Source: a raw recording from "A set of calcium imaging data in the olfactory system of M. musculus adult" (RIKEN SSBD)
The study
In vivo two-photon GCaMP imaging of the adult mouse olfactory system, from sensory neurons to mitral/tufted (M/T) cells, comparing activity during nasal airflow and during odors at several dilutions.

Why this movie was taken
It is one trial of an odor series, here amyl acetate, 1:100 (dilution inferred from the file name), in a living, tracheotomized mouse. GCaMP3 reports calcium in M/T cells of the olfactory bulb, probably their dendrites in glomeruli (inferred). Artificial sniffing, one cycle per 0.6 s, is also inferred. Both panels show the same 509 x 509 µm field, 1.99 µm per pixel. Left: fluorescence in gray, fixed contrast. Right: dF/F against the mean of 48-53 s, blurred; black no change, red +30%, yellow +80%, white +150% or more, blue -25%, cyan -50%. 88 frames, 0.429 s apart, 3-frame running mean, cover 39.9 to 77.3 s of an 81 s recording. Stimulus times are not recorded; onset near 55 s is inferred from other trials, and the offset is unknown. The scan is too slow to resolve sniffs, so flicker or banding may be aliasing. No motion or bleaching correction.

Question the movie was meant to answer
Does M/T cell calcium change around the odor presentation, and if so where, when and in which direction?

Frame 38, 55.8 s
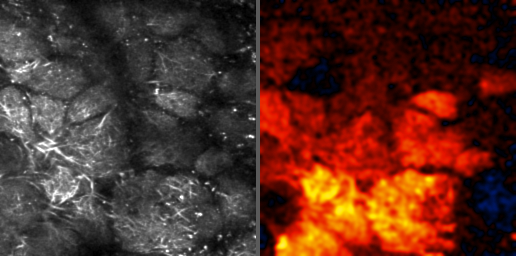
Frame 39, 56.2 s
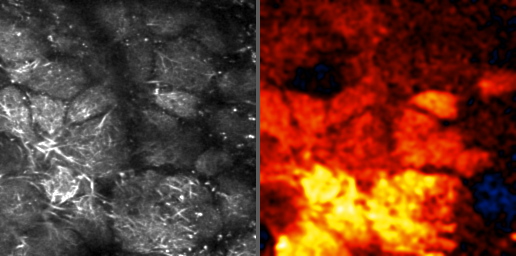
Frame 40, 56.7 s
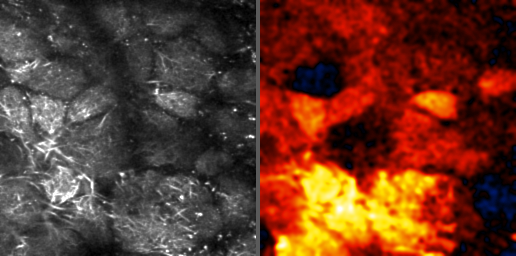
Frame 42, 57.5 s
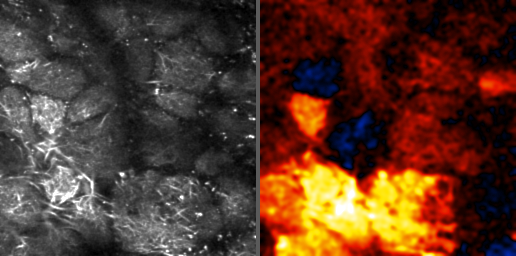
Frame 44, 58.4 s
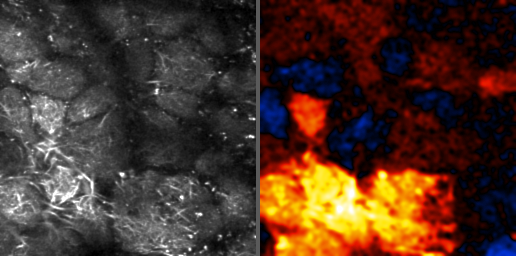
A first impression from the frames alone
One glomerulus goes excited, suppressed, then excited above reference. Frames: calcium climbs to about +50% by 56.7 s and falls to about -8 to -10% for most of the odor period. It then overshoots to about +41% at 68.3 s and fades by 69.6 s. Every phase fills the glomerulus and respects its seam, so movement or haze alone is unlikely. The notes report the same sequence in two other trials. Established: GCaMP in M/T dendrites reports the net of sensory drive and local inhibition, and OFF responses are a minority in mouse glomeruli. Inference: the overshoot needs rebound or a sensory off-response, because returning airflow drive alone should restore only the reference level.

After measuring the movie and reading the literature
One glomerulus fires at odor start and end
In a mouse smelling amyl acetate, one relay unit of the olfactory bulb brightened briefly when the odor apparently began, stayed below its resting level for about ten seconds, and brightened briefly again when the odor apparently ended, in 3 of 3 trials; what causes the second brightening is untested.

What cannot be tested comes first: no blank-air, other-dilution or sensory-terminal movie of this field was available, and stimulus times are inferred. The cause of the second peak is therefore open.

What is seen is solid. One oval glomerulus goes through three phases. Its mitral/tufted dendrites brighten at about 55.6 s to +81%, sink to about -14%, brighten again at 67.6 s to +67%, and return near reference by 73 s. This happens in 3 of 3 trials of the same animal (+99/-18/+84% and +85/-18/+75% in the others), and in 1 of 64 automatically drawn segments. Movement is at most 0.1 pixel; the sequence survives ring subtraction, another reference window and inversion of the running mean. Averaging widens the peaks but cannot create an undershoot or a second peak.

The first reader argued that the overshoot needs rebound or a sensory off-response. That does not follow. If the glomerulus prefers low amyl acetate and is suppressed by much, it would be excited both as odor rises and as it clears. The OFF peak coincides with the fall of strongly driven glomeruli. A second segment has both peaks without suppression, +46/-1/+39% after ring correction, and a glomerulus suppressed in all trials has no OFF peak. Over 40 non-excited segments without the oval, OFF size followed ON size (rho 0.32 raw, 0.53 ring-corrected), not depth of suppression.

Several measurements go against this. After ring correction only 2 of 41 non-excited segments keep both peaks; 4 of 6 local OFF peaks have no local ON and 6 of 8 ON peaks have no OFF. One segment is suppressed and has OFF without local ON, as rebound predicts, and the most deeply suppressed corner ROI climbs about 30 points. The neighbour below the oval loses its OFF peak after correction. Earlier block and ROI correlations were weak or not significant. So the sweep explanation is my preferred account of this one glomerulus only, at about 40%; rebound is about 25% and a valve or airflow pulse about 20%.

The source paper was not found in readable form; its Fig. S4A-S4B may plot these trials. The nearest paper opened, PMC8474650, counts both ON and OFF responses in 28 of 500 mitral/tufted measurements. PMC11908152 finds non-monotonic concentration responses common, and PMC13066794 discusses excitation after suppression. What is left as new is the below-reference plateau between two peaks in a single glomerulus. A dilution series and a blank-air switch would decide: the sweep account predicts sustained excitation at weaker dilutions.

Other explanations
1. Rebound or release from inhibition (about 25%). For: the oval overshoots after suppression; the segment at x 132, y 57 is at -7 to -9% and has OFF +30% (ring +20%) but no ring-corrected ON (0%); the ROI at x 241, y 178 has ON -3, plateau -7.5, OFF +17%; the corner ROI climbs from -22% to +5 to +9%, about 30 points. OFF step measured from the plateau does rise with depth (rho 0.35 raw, 0.32 ring-corrected), but that is partly built in because the plateau enters both terms. Against: of the 2 segments suppressed in 3 of 3 trials, one (x 56, y 78) shows no OFF peak; 15 of the 16 non-excited segments with both raw peaks were not suppressed in 3 of 3 trials, many diffuse.
2. Valve or airflow transient driving mechanosensitive input at both switches (about 20%). For: brief, similar peaks at both edges; 16 of 41 non-excited segments have both raw peaks, partly diffuse; preparation built around airflow. Against: 12 of 41 have ON without OFF and 4 have OFF without ON, so one common pulse is not enough. Untested without blank air.
3. Sensory neurons silenced at high concentration and recovering at offset (about 13%; peripheral form of the best explanation; inference only).
4. Movement, bleaching, haze, saturation, projection or averaging (about 2%): a running mean has only positive weights and cannot create an undershoot or a second peak; inversion retains both peaks (about +140 and +98%, a check, noisy). It does blur timing by about 1.3 s. The excerpt omits only the start and end of the recording and both peaks lie inside it. A single optical plane cannot exclude mixing from above or below.

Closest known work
Nearest: PMC8474650 (opened): two-photon imaging of mouse mitral/tufted glomeruli; 28 of 500 output measurements had both ON and OFF responses, others OFF-only or suppressed; complex types not seen in sensory input. Same: ON and OFF in one mitral/tufted glomerulus. Differs: the passages read do not describe suppression between the peaks. What is left as new: only the below-reference plateau between the two peaks, in one glomerulus.
PMC11908152 (opened): nearly half of mitral/tufted glomeruli are increasing-decreasing with concentration; odors include isoamyl acetate. Same: supplies the mechanism. Differs: steady concentrations; no ON/OFF pair found in the passages read.
PMC13066794 (opened): mitral/tufted glomeruli in Thy1-GCaMP6f mice; ON and OFF anticorrelated; rebound after suppression discussed. Differs: ON and OFF ensembles largely exclusive there.
PMC8059884 (opened): biphasic excitation-suppression in 26 of 748 glomerulus-odor pairs of glutamate drive. Differs: no offset peak found in passages read.
PMC6397952 (opened in part): mitral/tufted cells selective for concentration increments or decrements. Differs: one direction per cell.

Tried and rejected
Motion, duplicates, saturation; haze by ring subtraction; smoothing by inverting the running mean; reference window. The 8-px tile correlation (r 0.67-0.87 OFF-ON in suppressed tiles) is not used: tiles are not independent and the oval supplies many. Coarser blocks were weak (rho 0.21-0.22 ON, 0.02-0.08 depth); suppressed ROIs n=6 not significant (0.77, p=0.07; 0.60, p=0.28 without the oval, where depth gave -0.60). In a check, the 'all' correlation lines are invalid through an indexing bug; only 'excl oval' lines are used, and its segments include fragments. OFF against depth across 3 trials is too few to test. A guessed file name was refused.

